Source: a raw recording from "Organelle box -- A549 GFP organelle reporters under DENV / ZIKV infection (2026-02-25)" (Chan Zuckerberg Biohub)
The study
Live A549 human lung adenocarcinoma cells, each well carrying one GFP-tagged organelle marker (EDC4, MAP1LC3B, NCLN, ATP1B3 or GOLGA2), were imaged in 3D every 6 hours on a spinning-disk confocal in two uninfected wells, a Dengue-virus well and a Zika-virus well.

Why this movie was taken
It is one field of a systematic collection, not chosen for what it shows, so it may be uneventful. It comes from Zika well D2, one of 9 fields with this marker; 9 Dengue and 18 uninfected fields serve for comparison. Left: GFP-tagged MAP1LC3B, a marker for autophagosomes, as a maximum projection that may not span the full cell depth (gamma 0.7; brightest parts can saturate). Right: label-free phase reconstructed from brightfield, one plane. No channel reports which cells are infected. There are 4 frames, at 0, 6, 12 and 18 h after the first; filming began a few hours after virus was added, dose not given. Scale 0.352 µm per pixel. Cells can move, divide or detach unseen between frames. Bleaching, drift and focus are uncorrected.

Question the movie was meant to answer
In a well given Zika virus, do the GFP-MAP1LC3B signal's distribution and brightness, and the cells' shape and number, change over 18 h, and if so how?

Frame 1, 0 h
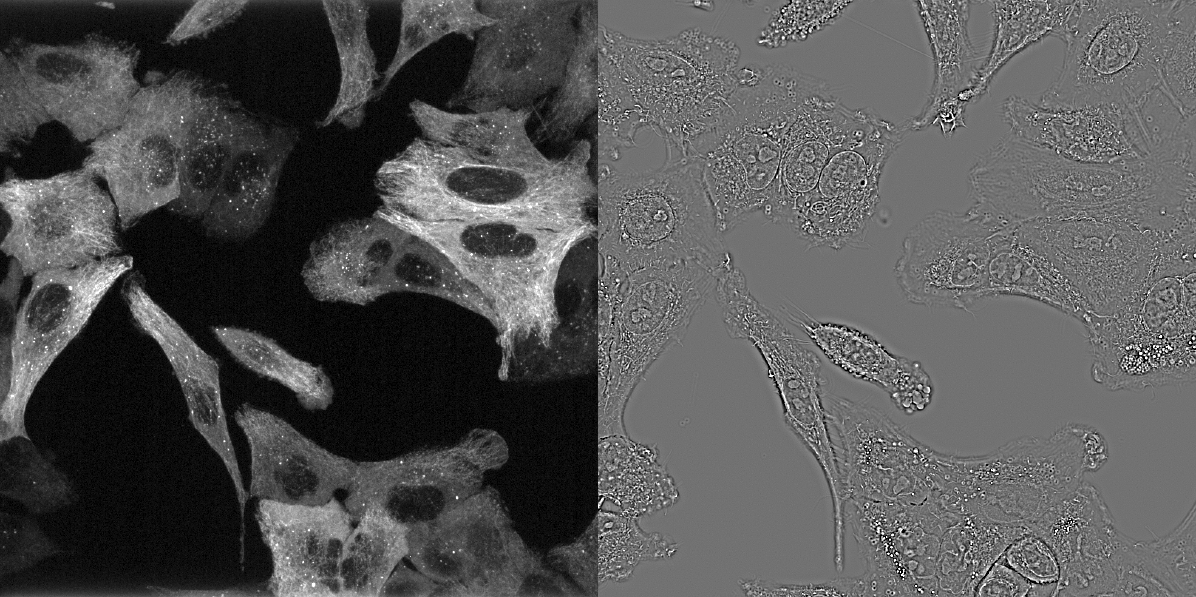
These A549 lung carcinoma cells carry GFP-MAP1LC3B, so the movie follows their autophagy machinery. LC3B normally cycles between a soluble cytosolic form and a lipid-linked form on autophagosome membranes, which later fuse with lysosomes. Puncta therefore mark probable autophagosomes, but their number reflects both formation and clearance. In other work, Zika virus replicates on remodelled ER and can both stimulate autophagy and block parts of it; the experiment asks whether that disturbs LC3B or the cells over 18 h.

At this point, a few hours after virus was added, most LC3B is in the cytoplasm rather than on vesicles. In many spread cells it traces fine filaments running toward the cell edge, probably microtubules, which LC3B is known to bind, while nuclei exclude much of it. Several cells hold scattered puncta, often near or over the nucleus, consistent with modest ongoing autophagy. Cells differ widely in brightness, probably through unequal reporter expression, and puncta stand out best in the dim ones, so brightness alone does not measure autophagy.

The culture is subconfluent, with flat, attached cells, some spindle-shaped, and clear nuclei and nucleoli in phase. One spindle cell has a blebbed end, perhaps a retracting tail or early stress. Nothing here identifies which cells are infected.

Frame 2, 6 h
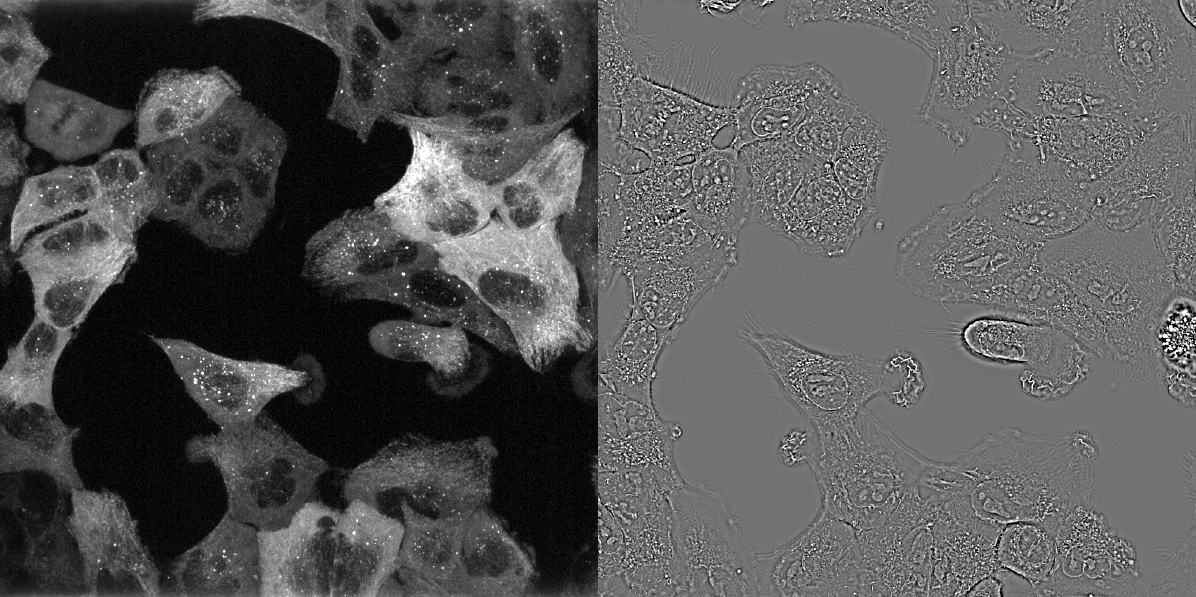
LC3B is gathering onto more conspicuous vesicles in a few cells, not across the field. The dim cells beside the bright cluster carry more bright puncta than before, and the two compact cells in the gap hold many, but bright puncta per cell area over the whole field have not risen. LC3B elsewhere stays mostly diffuse or filamentous, especially toward spread edges. The punctate cells have probably accumulated autophagosomes, through faster formation, slower clearance or both. GFP-LC3B aggregates or a shift in focal depth could contribute, and Zika, ageing medium or crowding could be the trigger.

The culture is dividing. In the left-hand group one cell has lost its nuclear outline and its LC3B filaments; a narrow bar excludes LC3B, with brighter zones on either side, which fits a metaphase plate within its spindle. It keeps only a few puncta, and in other work new autophagosome formation is repressed during mitosis (PMC7138195).

The cells remain attached and motile. Both compact cells have ruffled fronts, and retraction fibres trail behind them, the pattern of migrating cells. If one is the earlier spindle cell, which I cannot confirm across six hours, its blebbed end was more likely a leading edge than a retracting tail or stress. At the right margin, one rounded, densely granular cell with little LC3B signal is probably dying, but there is no widespread loss of cells.

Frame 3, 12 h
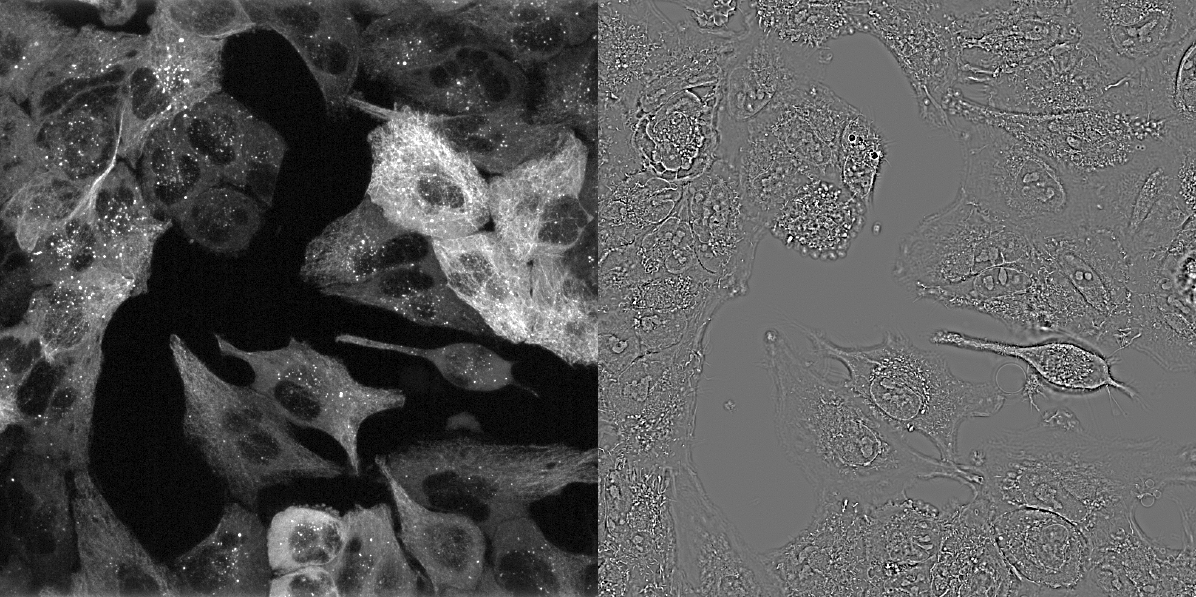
LC3B vesicles now follow different courses in different cells, so the well shows no uniform autophagy response, although bright puncta have become denser across the field as a whole. In the crowded group on the left, where LC3B was mostly diffuse or filamentous at 6 h, many cells now carry dense puncta, some clustered, and bright puncta per cell area have roughly doubled, so autophagosomes have probably accumulated there. Neighbours could have moved in, however. The two compact cells in the gap diverge: the likely successor of one has lost most of its bright puncta, while that of the other, now a spindle cell, keeps its share. Vesicles can therefore probably be cleared, unless focus or identity differs. The dim pair keeps its puncta near the nuclei, and the bright cluster shows a clearer filament network alongside its vesicles.

Cells have spread into the upper-left gap, and the spindle cell extends a long process. Vacuolation begins: in the left-hand group, clear spaces that lack LC3B surround the granular centre of one cell. In the multi-cell island, one cell has become compact and coarsely granular and its neighbour holds small vacuole-like bodies. These changes suggest stress or early death, possibly viral. The two island cells carry few bright puncta, whereas their island neighbours have gained them.

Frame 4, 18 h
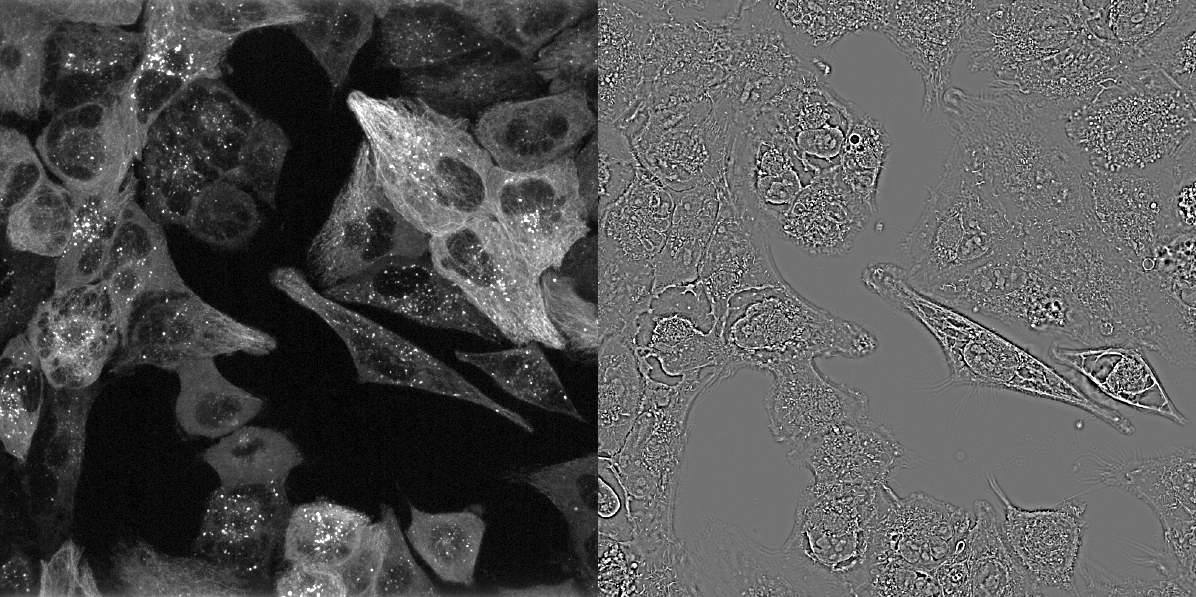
Vacuolation spreads and is now the clearest change. At least six cells, in the left-hand group, the island, the lower edge and the gap, hold large clear spaces in phase, some nearly encircling the nucleus or granular centre and up to about 20 µm long. LC3B is largely absent from many of these spaces, so a left-hand cell looks foamy; they are not simply enlarged LC3B vesicles. Zika causes vacuoles derived from swollen ER in other cells (PMC6971992), and three uninfected fields show no comparable vacuolation by this age. A viral effect is therefore plausible, though no marker shows infection.

Bright LC3B puncta are about as dense across the field as at 12 h, but cells redistribute them. In the bright cluster the diffuse signal falls and puncta grow, gathered beside the nucleus in one cell, while filaments still run to the edges. Bleaching could dim the diffuse pool but would not enlarge puncta; a focus shift might reveal more. The lower cell of the dim pair gains puncta, whereas its partner does not. Vesicles may be moving along microtubules toward the cell centre.

Two slender, puncta-bearing cells, one strongly vacuolated, lie where one spindle cell was, through division or immigration. Near the lower gap, a cell with diffuse LC3B around a dark bar is probably in mitosis. The island stays attached and there is no widespread cell loss, but the cells no longer gain ground as they did up to 12 h.

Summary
LC3B moves between a soluble pool and autophagosome membranes, so its puncta reflect the balance between vesicle formation and clearance. At 0 h, most cells kept LC3B diffuse or along fine, probably microtubular filaments, with small, scattered puncta. At 6 h, only a few cells, the dim pair and the compact cells in the gap, had conspicuous puncta. The field-wide rise came between 6 and 12 h, mainly in the crowded left-hand group and the multi-cell island, while one compact cell's likely successor lost most of its bright puncta. At 18 h the overall density held, with puncta growing in the bright cluster and at the lower edge. Autophagosomes have probably accumulated, through faster formation, slower clearance or both.

Cells kept migrating, and a metaphase-like cell at 6 h and a probable one at 18 h show that some still divided. Clear vacuoles appeared in one left-hand cell and an island cell at 12 h and in at least six cells by 18 h, but most cells remained attached.

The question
The movie answers partly. LC3B distribution changed: bright puncta rose from about 14 to 19 per 1000 µm² of cell, unevenly and mostly between 6 and 12 h. In three uninfected fields their density stayed level or fell, and in a second Zika field it rose from a lower start; a Dengue field showed no clear rise. Mean brightness per cell area fell by about a fifth, but two of the three uninfected fields dimmed similarly, so bleaching or spreading may explain it. Shape changed through migration and late vacuolation, which the uninfected fields lack. The area the cells cover grew from about 54 to 71% by 12 h and then stalled (65% at 18 h), whereas uninfected fields kept filling. There was no obvious large cell loss; in other work A549 cells given a high Zika dose start to round up at around 24 h (PMC9431523). A Zika effect is plausible, but infection is unmarked, the Zika fields share one well, and focus, starting density and reporter brightness differ.

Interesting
1. Neighbouring cells respond differently. At 18 h, a heavily punctate cell at the lower edge sits beside almost diffuse ones. One diffuse cell is probably in mitosis, so cell cycle explains part of this; infection state or reporter level could explain the rest. Staining viral envelope protein or double-stranded RNA after imaging would test whether puncta follow infection.

2. Vacuoles accompany different LC3B patterns: the island stays dim with moderate puncta, while a left-hand cell looks foamy at 18 h. LC3B is absent from many of the clear spaces. Swollen ER, as reported for Zika (PMC6971992), macropinosomes, degenerating lysosomes or one cell engulfing another could produce this. I am fairly sure of vacuolation, not its type. ER, lysosome and membrane markers, with electron microscopy, would distinguish these.

3. LC3B filaments persist in the bright cluster while puncta grow. Microtubules may hold a reserve of LC3B or carry vesicles inward, although high expression could exaggerate binding. I am fairly sure of the filaments, less of their role. Tubulin labelling, nocodazole and a lipidation-defective LC3B would test it; bafilomycin would separate faster formation from slower clearance.

